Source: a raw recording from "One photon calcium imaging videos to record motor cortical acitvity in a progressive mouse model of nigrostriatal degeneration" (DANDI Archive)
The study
The authors image primary motor cortex (M1) repeatedly, at several ages, in MitoPark mice, which progressively lose nigrostriatal dopamine neurons, and in control mice, during a reach-to-grasp task. It asks how motor cortical activity and skilled movement change as striatal dopamine declines.

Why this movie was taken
It is one recording of many, not chosen for what it shows. It is from control mouse ncb1788 at the 20-week age point, freely moving; no reach times are given. Virally delivered CaMKII-GCaMP6f (brighter when calcium rises as a neuron fires) labels excitatory neurons, listed as layer 5 intratelencephalic. A prism lens gives a side view; the head-mounted one-photon microscope ran at 20 Hz. Left: fluorescence with out-of-focus glow; any blood vessels look dark. Right: same field, local dF/F with field-wide changes removed, zeroed at each pixel's 25th percentile, from -0.4% (black) to +5.1% (white); active neurons appear as bright spots, but vessel edges can also show with motion or width changes. Seven raw frames are averaged per frame (0.35 s), 171 frames, 0 to 59.45 s, an excerpt of a longer session. No motion or bleaching correction was applied here; scale not recorded; the view may be rotated or mirrored.

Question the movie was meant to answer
Which M1 neurons are active, when and where, in a control mouse during a reach-to-grasp session?

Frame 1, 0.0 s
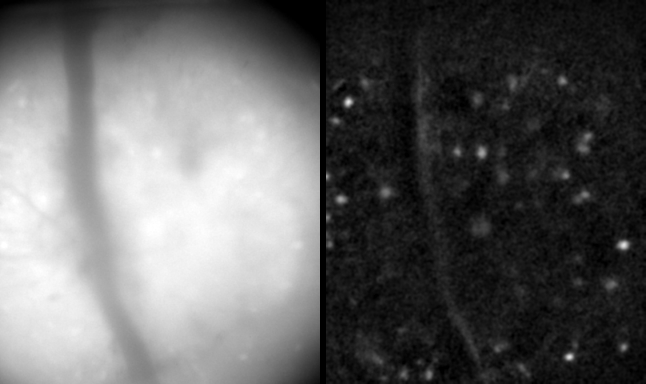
Excitatory neurons in the primary motor cortex of a healthy control mouse are being watched through a prism beside them, as the animal moves freely. Listed as layer 5 intratelencephalic cells, they connect cortical areas and, as known from other work, project to striatum on both sides (PMC10601372), so they feed the circuit that nigrostriatal dopamine modulates. When such a cell fires, calcium enters through voltage-gated channels and GCaMP6f brightens; a brief burst fades over several hundred milliseconds, so each spot reports recent firing rather than single spikes. The recording asks which cells join in, and when, with dopamine input intact, as a reference for mice that lose it.

At the start the population is sparsely active: roughly two to three dozen compact, soma-like spots stand above their own baselines on both sides of a large vessel, while most of the tissue stays near baseline. A few cells, such as one near each lateral edge, are much brighter, probably from stronger recent firing, and neighbours are often unequal. A broader, dim patch several cell widths beyond the vessel is probably a cell out of focus. The vessel is dark because blood carries no indicator and absorbs light; the faint line along its wall suggests slight displacement or a diameter change, not firing. Without reach times, no behaviour can be assigned.

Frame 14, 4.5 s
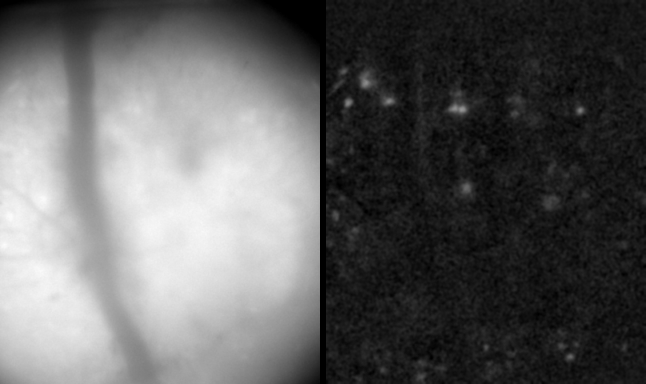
The active ensemble turns over: most cells that were firing at the start fall quiet over about four seconds, then a smaller, largely different set switches on. The decline is not uniform. The bright cell near one lateral edge first climbs, peaking at about 1.4 to 2.1 s, then fades but remains detectable; its slow decline suggests that it kept firing at a falling rate. Its counterpart at the opposite edge dims to less than half by 1.8 s, brightens again at 2.1 to 2.4 s and then fades almost to baseline, so it probably fired a second, weaker burst. By 3.8 s few cells stand above baseline.

By 4.5 s, a close pair of neurons beyond the vessel, two near the bright edge cell and a few scattered ones have risen within 0.7 s, as expected from new bursts. The broad patch beyond the vessel rose at 1.4 s and then vanished, supporting an out-of-focus active cell. The near-synchronous fading may reflect shared input or a change in behaviour, but a small focus shift could contribute.

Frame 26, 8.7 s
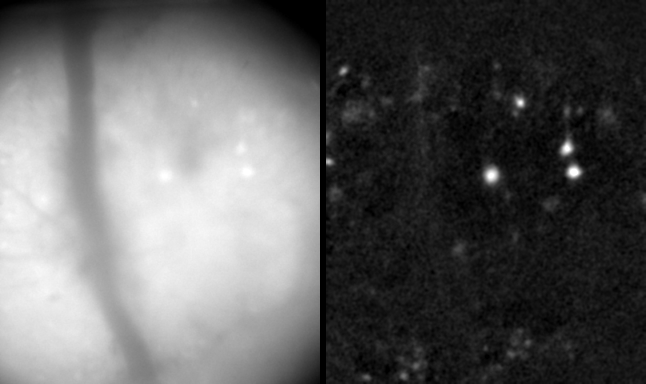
Activity passes from one group of neurons to another, and four cells beyond the vessel then fire together. The cells that had just begun to rise on both sides of the vessel mostly peak at 5.2 to 5.6 s and fade unevenly over the next three seconds. Meanwhile the four take turns: one member of a close pair far beyond the vessel peaks near 5.2 s, a cell higher in the field at 5.6 s, the other pair member near 6.3 s, and a mid-field neuron, rising from about 5.2 s, at 7.0 s.

After partly decaying, all four brighten again, this time almost in step. One of the pair leads from 7.7 s, the other three rise by 8.4 s, and all are bright by 8.7 s. Three stand out even in the uncorrected fluorescence, so these are strong calcium rises, probably from high-rate bursts. The change from staggered to nearly simultaneous firing suggests shared input or local recurrent excitation, though neither can be tested here. Because some cells brighten while others fade with the vessel in place, a focus shift is an unlikely main cause.

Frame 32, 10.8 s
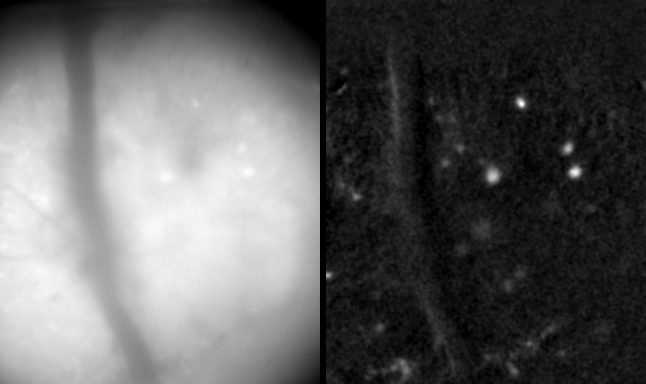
The four co-active neurons hold their calcium high together for about a second, then wind down together. All stay bright through 9.8 s, the fourth having strengthened by 9.4 s, and by 10.8 s all are dimmer but well above baseline. A single brief burst would have faded sooner, so they probably kept firing before their rates fell. Their shared time course strengthens the case for common drive, although display saturation hides their exact peaks.

Around them, weaker cells take brief turns: one beside the vessel rises at 9.1 s, peaks at 9.4 s and is nearly gone by 10.5 s, as a neighbour becomes visible from 10.1 s. Such short transients fit brief bursts.

At 10.8 s the vessel brightens along one wall and darkens along the other as the bright cells shift the same way, so the tissue has moved sideways, probably with the animal. Faint round spots newly visible beyond the vessel may be active cells, but the thin streaks are probably displacement.

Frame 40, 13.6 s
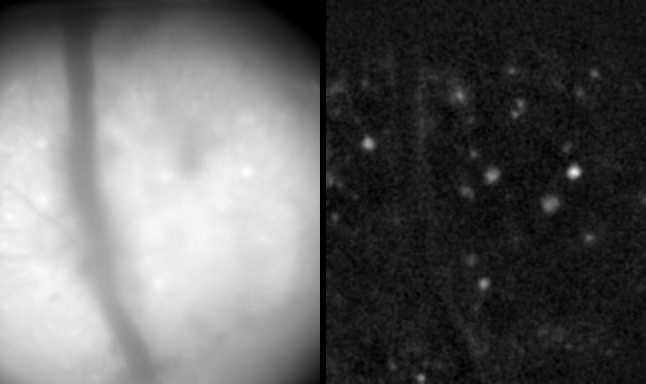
The four co-active neurons stop behaving as a unit, and a new, scattered ensemble switches on. All four dim through 12.2 s, then diverge: the cell farthest up the field and one of the close pair sink toward baseline, the cell nearest the vessel stays moderately bright, and the other pair member brightens again by 13.6 s. Shared drive may have started their joint episode, but its end probably reflects each cell's own inputs and excitability.

By 12.6 s few other cells are active. One near the pair is just rising; by 13.3 s it is clearly bright, joined by a cell across the vessel and another well below the group. Several weaker cells follow at 13.6 s. This staggered onset within about a second fits renewed input reaching a dispersed subset, possibly with a change in behaviour.

The vessel-edge contrast and streaks fade by 12.2 s as the tissue returns, supporting displacement. A broad patch that peaked at 11.2 s fades more gradually, so it is probably an out-of-focus cell.

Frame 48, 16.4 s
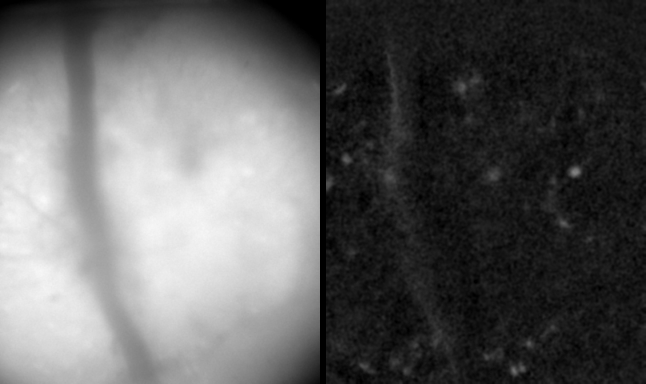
The scattered ensemble winds down cell by cell, without an equally strong group replacing it. Most of its members are still bright at 14.0 s, but the cell well below the main group is dim by 15.0 s, and the one across the vessel fades over about two seconds. The brightest neuron, which is also one of the earlier co-active pair, stays high through 15.0 s and is still clearly active at 16.4 s, while its mid-field neighbour declines more slowly to a dim glow. Cells that switched on within about a second therefore switch off at different times, probably because their firing continued for different durations.

A neuron near the lateral edge across the vessel rises by 15.4 s and stays visible, so some recruitment continues. The paired bright and dark vessel walls at 14.7 s again mark movement. At 16.4 s one wall is bright again, but the small spots along the lower field begin to rise at about 15.7 to 16.1 s, while the tissue is displaced the other way, so some are probably newly active cells. A tilt or focus shift could exaggerate the fading.

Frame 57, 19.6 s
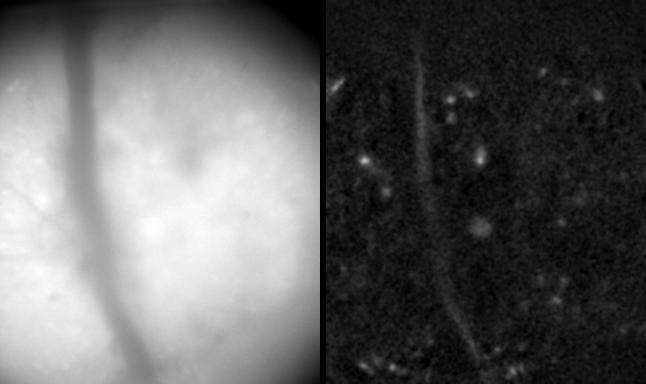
The population picks up again: a new ensemble is recruited in sequence as the previous brightest neuron fades to a dim glow by 18.2 s. By 17.5 s, a tight cluster beyond the vessel and a cell near the far edge are bright. That edge cell fades within about a second, while different members of the cluster take the lead until about 18.9 s, then dim. Neighbours firing in one window but peaking separately probably share some input.

A mid-field neuron appears by 17.1 to 17.5 s, and a second signal abutting it joins from 17.8 s, giving an elongated spot that is strongest from 18.9 s; these are probably two touching cells whose balance shifts. Across the vessel, one cell rises by 18.2 s, followed by its neighbour, which overtakes it by 18.9 s. A broad round patch brightens, dims and returns, as expected from repeated firing of an out-of-focus cell.

The vessel-wall line almost vanishes at 18.2 s and lies on the opposite wall at 19.6 s, so the tissue moved back past its resting position. One lower-field spot climbs smoothly to a peak near 18.2 to 18.5 s whichever wall is bright, as an active cell would, though others may be displacement.

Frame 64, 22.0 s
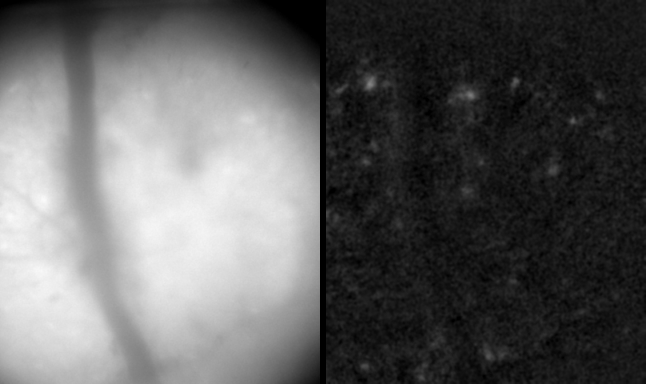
The ensemble recruited near 18 s shuts down, and activity passes to a few neurons on both sides of the vessel. The mid-field pair and the two cells across the vessel fade smoothly in parallel from 19.6 s, leaving only dim spots by 21.3 s; the broad out-of-focus patch is gone by 21.0 s. Such gradual declines fit firing that tapers or stops while calcium clears and GCaMP unbinds it.

One member of the earlier tight cluster dims by 20.3 s, brightens by 21.0 s and peaks near 21.3 s, along with a neuron farther from the vessel. Both begin to dim as a cell across the vessel rises at 21.7 s and strengthens by 22.0 s, when a fainter cell toward the far side also appears. The cluster cell's return suggests renewed input, perhaps shared with its partner.

Its rise while others faded, before the vessel-wall line vanished at 21.7 s, argues against movement as the main cause. The lower-field spots mostly fade over one to two seconds rather than switching with that line, and one brightens again at 21.0 to 21.3 s, so these are more likely active cells than displacement.

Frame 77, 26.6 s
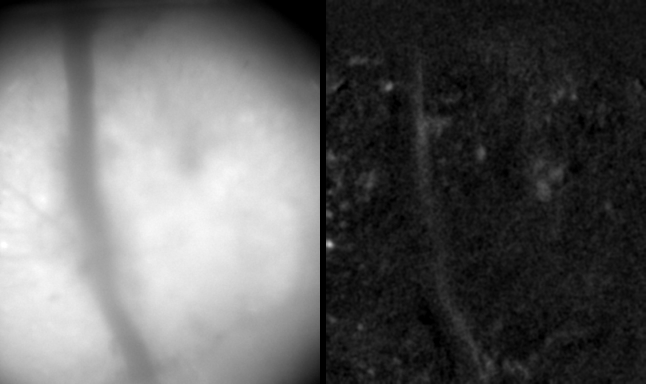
The neurons active at 22 s go quiet, and a broader, dispersed ensemble then fires briefly around 25 s. The bright cells on both sides of the vessel dim by 23.4 s, when a small cluster far from the vessel is already visible. A cell beside the vessel is bright at 24.5 s, and by 25.2 s many small, soma-like spots stand out on both sides. Most of those beyond the vessel fade by 25.9 s, as expected from short bursts, probably under shared input. A few cells on the near side last longer, and one at the lateral edge strengthens from 25.5 s to 26.6 s.

The tissue also swings back and forth: paired bright and dark vessel walls appear at 22.7 and 24.5 s, and the opposite wall brightens by 26.6 s. The 25.2 s group is clear when that contrast is nearly absent, so sideways movement alone is unlikely, though a focus shift could reveal several cells together. The broad patches at 26.6 s may be out-of-focus cells or displacement. A diffuse glow beside the vessel wall, faint by 26.2 s and branch-like by 26.6 s, could be either as well.

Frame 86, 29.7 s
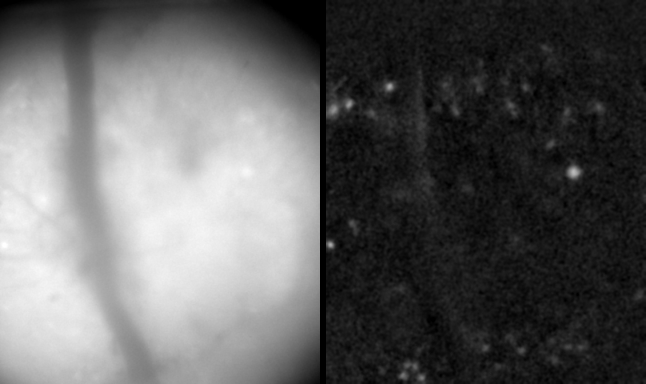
The population sinks into a lull near 28 s, then a new dispersed ensemble is recruited. The lateral-edge cell is the exception: it peaks near 27.6 s and declines so slowly that it stays bright through the lull, probably from continued firing, and has lost about 40% of its peak only by 29.7 s. A neighbour above it is active only briefly around 27.6 to 28.0 s.

By 28.7 s a mid-field neuron and a near-side cell have switched on. The first is almost gone by 29.7 s, as expected from a short burst, while the second persists. A cell far beyond the vessel rises from 29.0 s, is bright by 29.4 s and stronger at 29.7 s, standing out even in the uncorrected fluorescence, so its calcium rise is large. It lies where one of the co-active pair fired from about 8 to 17 s, so the same neuron has probably been recruited again. Many weaker soma-like spots join on both sides, probably through shared input, though the returning vessel-wall line means movement may add to some.

The broad patches persist at 27.3 s without wall contrast and return at 28.7 s, favouring out-of-focus cells.

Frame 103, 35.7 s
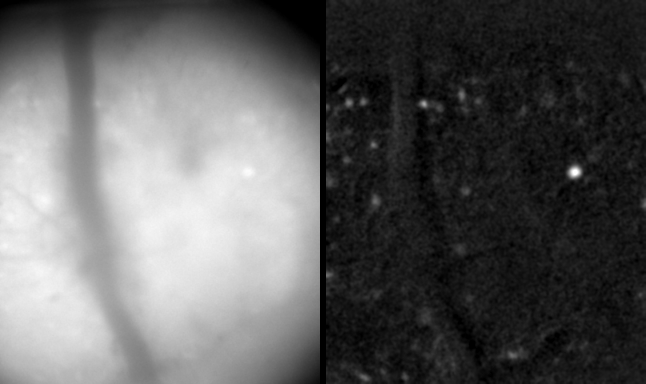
One neuron keeps firing while the population around it turns over. The cell far beyond the vessel is brighter by 30.4 s and stays so through 35.7 s, also standing out in the uncorrected fluorescence. Because GCaMP6f would clear much sooner after one burst, this cell probably fires repeatedly for about six seconds, though display saturation hides changes in its rate. It stays bright as the vessel-wall contrast vanishes at 32.9 s, returns, and switches walls by 35.7 s, so movement does not explain it.

Other cells take shorter turns. The near-side cell that persisted at 29.7 s peaks at 30.4 s and decays to about a third of that by 32.9 s, while a cell between it and the vessel bursts from 31.8 s and peaks at 32.5 s. As that burst fades, the first cell fires strongly again at 33.6 to 34.6 s, now in step with an adjacent neuron; both have dimmed by 35.7 s, consistent with shared input. Broad patches in the middle of the field come and go, probably out-of-focus neurons. A cell just beyond the vessel is active weakly at 32.5 s and strongly from 35.0 s, peaking at 35.3 s, and two small near-side spots appear at 35.7 s, though movement may contribute there.

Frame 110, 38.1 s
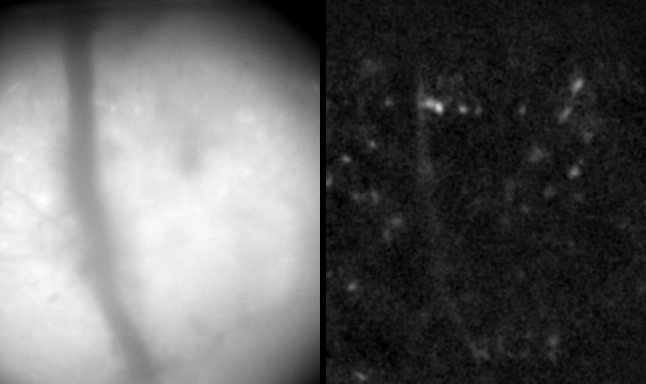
The long-firing neuron far beyond the vessel finally winds down, and activity spreads to neighbours and to a cluster nearer the vessel. Its calcium is still high at 36.0 s, then falls gradually until it is modest but above baseline at 38.1 s. This decline is slower than expected from clearance after one brief burst, so its firing probably tapered rather than stopping abruptly. A neighbour switches on by 36.4 s and fades by 38.1 s, and other cells nearby are recruited, perhaps through shared input.

Beyond the vessel, a cluster lights up at 36.0 s, and one member leads from 36.4 s before dimming. On the near side, one cell rises abruptly at 36.8 s, peaks at 37.1 s and halves within about 0.7 s, as expected from a short burst. At 38.1 s a close pair beside the vessel brightens within one frame, as expected from new bursts, and two elongated far-side spots that had been rising brighten as well. The vessel-wall line returns then too, so movement may exaggerate the dimmer spots, but it is too small to account for so large a rise in the pair.

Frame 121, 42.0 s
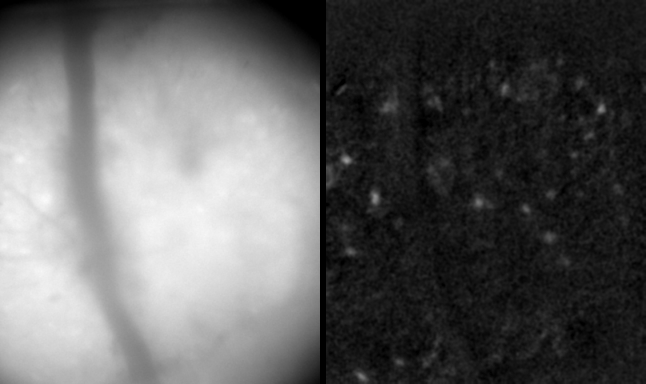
Activity passes from neurons clustered around one stretch of the vessel to a weaker set farther along it. One member of the pair beside the vessel is strongest at 38.5 s, then declines over about two seconds, and an elongated far-side cell peaks at 38.8 to 39.2 s and fades similarly. Both stay bright as the vessel-wall line fades at 38.8 s, so movement does not explain them. Several near-side cells are bright by 38.8 s, and two more cells beyond the vessel are active around 39.5 to 39.9 s. As these fade, a near-side neuron stands out from 40.6 s and remains active at 42.0 s, probably through repeated firing. A mid-field cell active at 38.8 to 39.5 s dims, returns at 40.6 s, dims again and rebrightens at 42.0 s, as expected from intermittent bursts, while a neighbour holds steady from 40.6 s. The shift suggests changing input, but the unknown orientation prevents any depth reading.

Two further cells join late: one near the far lateral edge fires from 40.9 s and peaks at 41.3 to 41.6 s, and a second near-side neuron switches on at 42.0 s. By 42.0 s, broad patches appear alongside a dark vessel wall; they may be out-of-focus cells or displacement.

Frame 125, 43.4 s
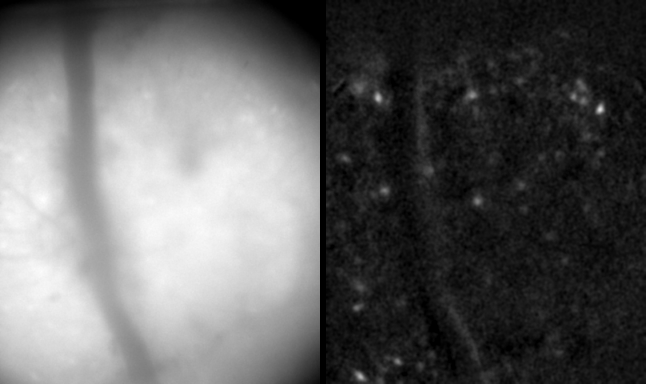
The active set shifts again, this time toward neurons at the vessel's upper end and near the far lateral edge. The far-edge cell, weak at 42.3 s after a smaller rise a second earlier, brightens again by 42.7 s and is strongest at 43.0 to 43.4 s, with several neighbours joining it. Their rise begins while vessel-wall contrast is nearly absent, so new firing, perhaps driven by shared input, explains it better than sideways movement.

Meanwhile, the near-side neuron that had just switched on peaks at 42.3 s and then fades, as expected from a brief burst. The cell below it dims, and a compact spot just beside it, probably a neighbour, is active by 43.0 s. The mid-field cell stays bright throughout, as expected from repeated firing, while two cells beyond it decline.

Two compact spots flanking the upper vessel appear at 43.0 s with the bright wall line. They may be new bursts, but the near-side one replaces a diffuse patch, so a focus shift could have sharpened a cell already active. The other broad patches come and go and remain ambiguous.

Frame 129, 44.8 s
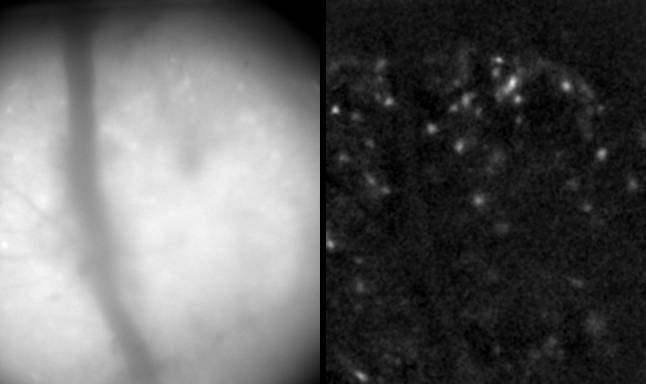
The population broadens its firing in sequence, with recruitment strongest in the upper tissue on both sides of the vessel. New cells appear by 43.7 s. Two near-side neurons peak around 44.1 s; one then dims while the other stays bright. Beyond the vessel, a small cluster becomes active and its leading member changes from frame to frame. A group above it starts at 44.1 s and is strongest at 44.8 s, also showing in the uncorrected fluorescence. Such staggered onsets fit a shared drive reaching cells at different times, or local recurrent excitation.

Elsewhere the far-edge cell fades as another below it takes over by 44.1 s, and a cell close to the vessel switches on only at 44.8 s. The mid-field neuron remains active throughout, probably firing repeatedly.

Vessel-wall contrast disappears over this second, so sideways displacement is an unlikely source of the late spots, but a focus shift may sharpen the upper group, and the faint arc near the far edge is probably not firing.

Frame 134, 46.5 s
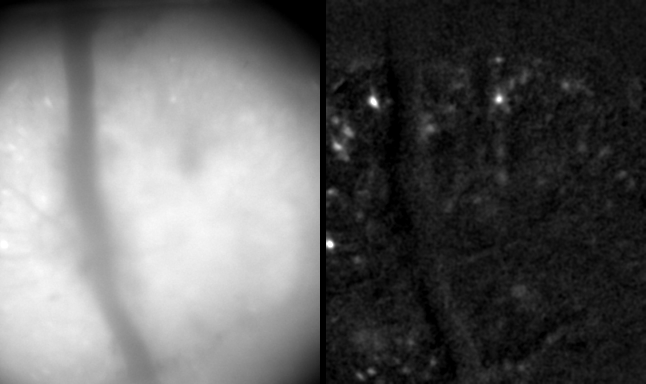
Firing moves away from the broad upper ensemble into a few strongly active neurons, most on the near side of the vessel. The upper group beyond the vessel and the mid-field cell fade from 45.5 s; the latter has lost most of its rise by 46.5 s, so its long run of repeated firing is probably ending. A tight near-side cluster rises at 45.1 s, is bright by 45.5 s and stays active as its leading member changes, which fits shared drive with separate spike timing. The cell at the near lateral edge strengthens throughout.

A near-side neuron by the upper vessel switches on at 45.8 s and climbs through 46.5 s; another beyond the vessel follows at 46.2 s. Both show in the uncorrected fluorescence, and both began before the strong vessel darkening at 46.5 s, so movement is not their main cause. The first tapers into a faint upward process at 45.8 to 46.2 s, possibly a calcium-filled apical dendrite, which would hint that the pia lies that way.

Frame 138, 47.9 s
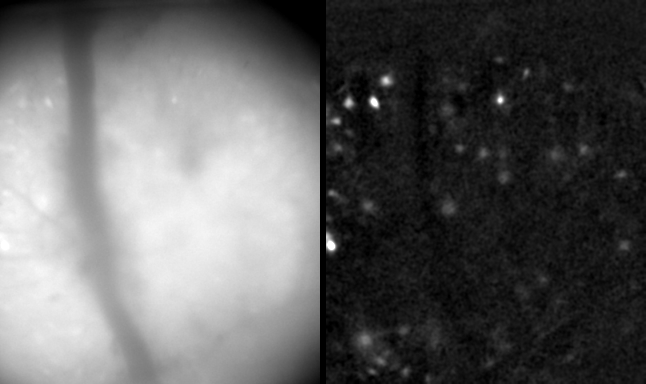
Three strongly active neurons keep firing while weaker cells are recruited around them in two steps. The near-side cell by the upper vessel, the one beyond the vessel and the near lateral-edge cell stay bright for the whole 1.4 s, longer than GCaMP6f should glow after one brief burst, so they probably fire repeatedly. The first two stay bright after the vessel-wall contrast disappears at 46.9 s, again arguing against movement.

Beyond the vessel, a scattered row of cells appears by 46.9 s, is clearest at 47.2 s and then dims slightly, as expected from brief, perhaps shared, input. The tight near-side cluster meanwhile weakens. Two neurons flanking the upper near-side cell emerge at 47.6 s and are bright by 47.9 s, suggesting local recruitment, through common drive or recurrent excitation.

The upper near-side cell keeps its faint upward process through 47.6 s, and the bright cell beyond the vessel tapers the same way, modestly strengthening the apical-dendrite reading. Softer round spots appearing late on both sides are probably out-of-focus cells, though a focus shift could contribute.

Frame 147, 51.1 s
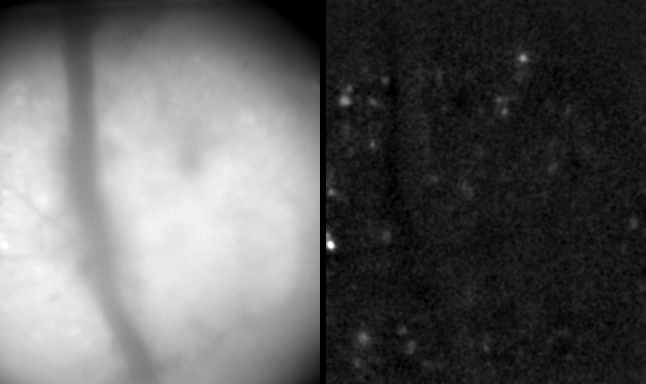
The population sinks into another lull as the upper ensemble stops firing, while the near lateral-edge neuron carries on. The three near-side cells by the upper vessel are all very bright at 48.3 s, then fade together to dim spots by 50.4 s. The strong cell beyond the vessel declines over the same period. This shared decline over about two seconds is slower than clearance after one brief burst, so firing probably tapered as common drive waned. The edge cell stays bright to 51.1 s, so its drive or excitability probably differs.

Near the outermost near-side cell, activity passes between neighbours. A partner just above it emerges by 49.7 s and is the brighter of the two at 50.4 s, and from 50.7 s a third neuron, immediately beside the outermost cell and overlapping its image, begins to rise. By 51.1 s, a new cell high beyond the vessel has also switched on.

The lull remains at 50.4 s with little vessel-wall contrast, so sideways movement does not explain it, though a focus shift could deepen it. Diffuse patches and streaks beside the vessel at 49.0 to 50.0 s are probably partly displacement.

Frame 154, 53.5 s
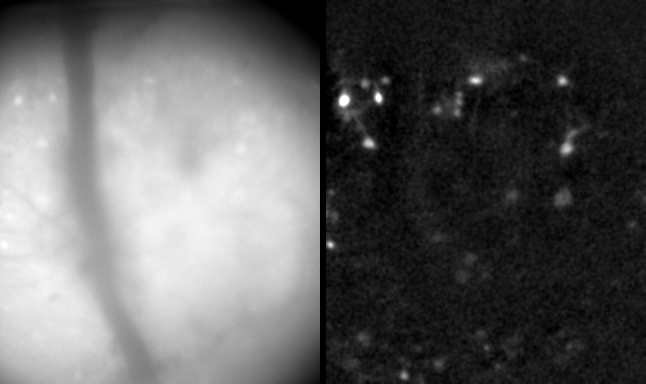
The upper ensemble recovers from the lull through staggered recruitment on both sides of the vessel. The outermost near-side neuron, a close neighbour of the one that fired around 48 s, strengthens from 51.4 s and stays very bright to 53.5 s, longer than one brief burst would explain, so it probably fires repeatedly. An upper neighbour is brightest around 51.8 to 52.5 s and then fades as a cell just below it takes over from 53.2 s. Beyond the vessel, a vertical chain of spots peaks around 52.5 to 52.8 s; as it dims, a cell above it and two toward the far side brighten. One of these is the upper member of the pair that was co-active near 9 s. This sequence fits shared drive reaching cells at different times, or local recurrent excitation. Meanwhile, the lateral-edge neuron finally weakens.

A lower near-side cell, at the position of one active around 14 s, and the far-side pair cell show thin processes slanting upward, probably calcium-filled dendrites, though the first could instead join the bright outermost cell. The chain may be stacked somata or a beaded dendrite. Vessel-wall contrast stays weak throughout, so sideways movement is an unlikely main cause.

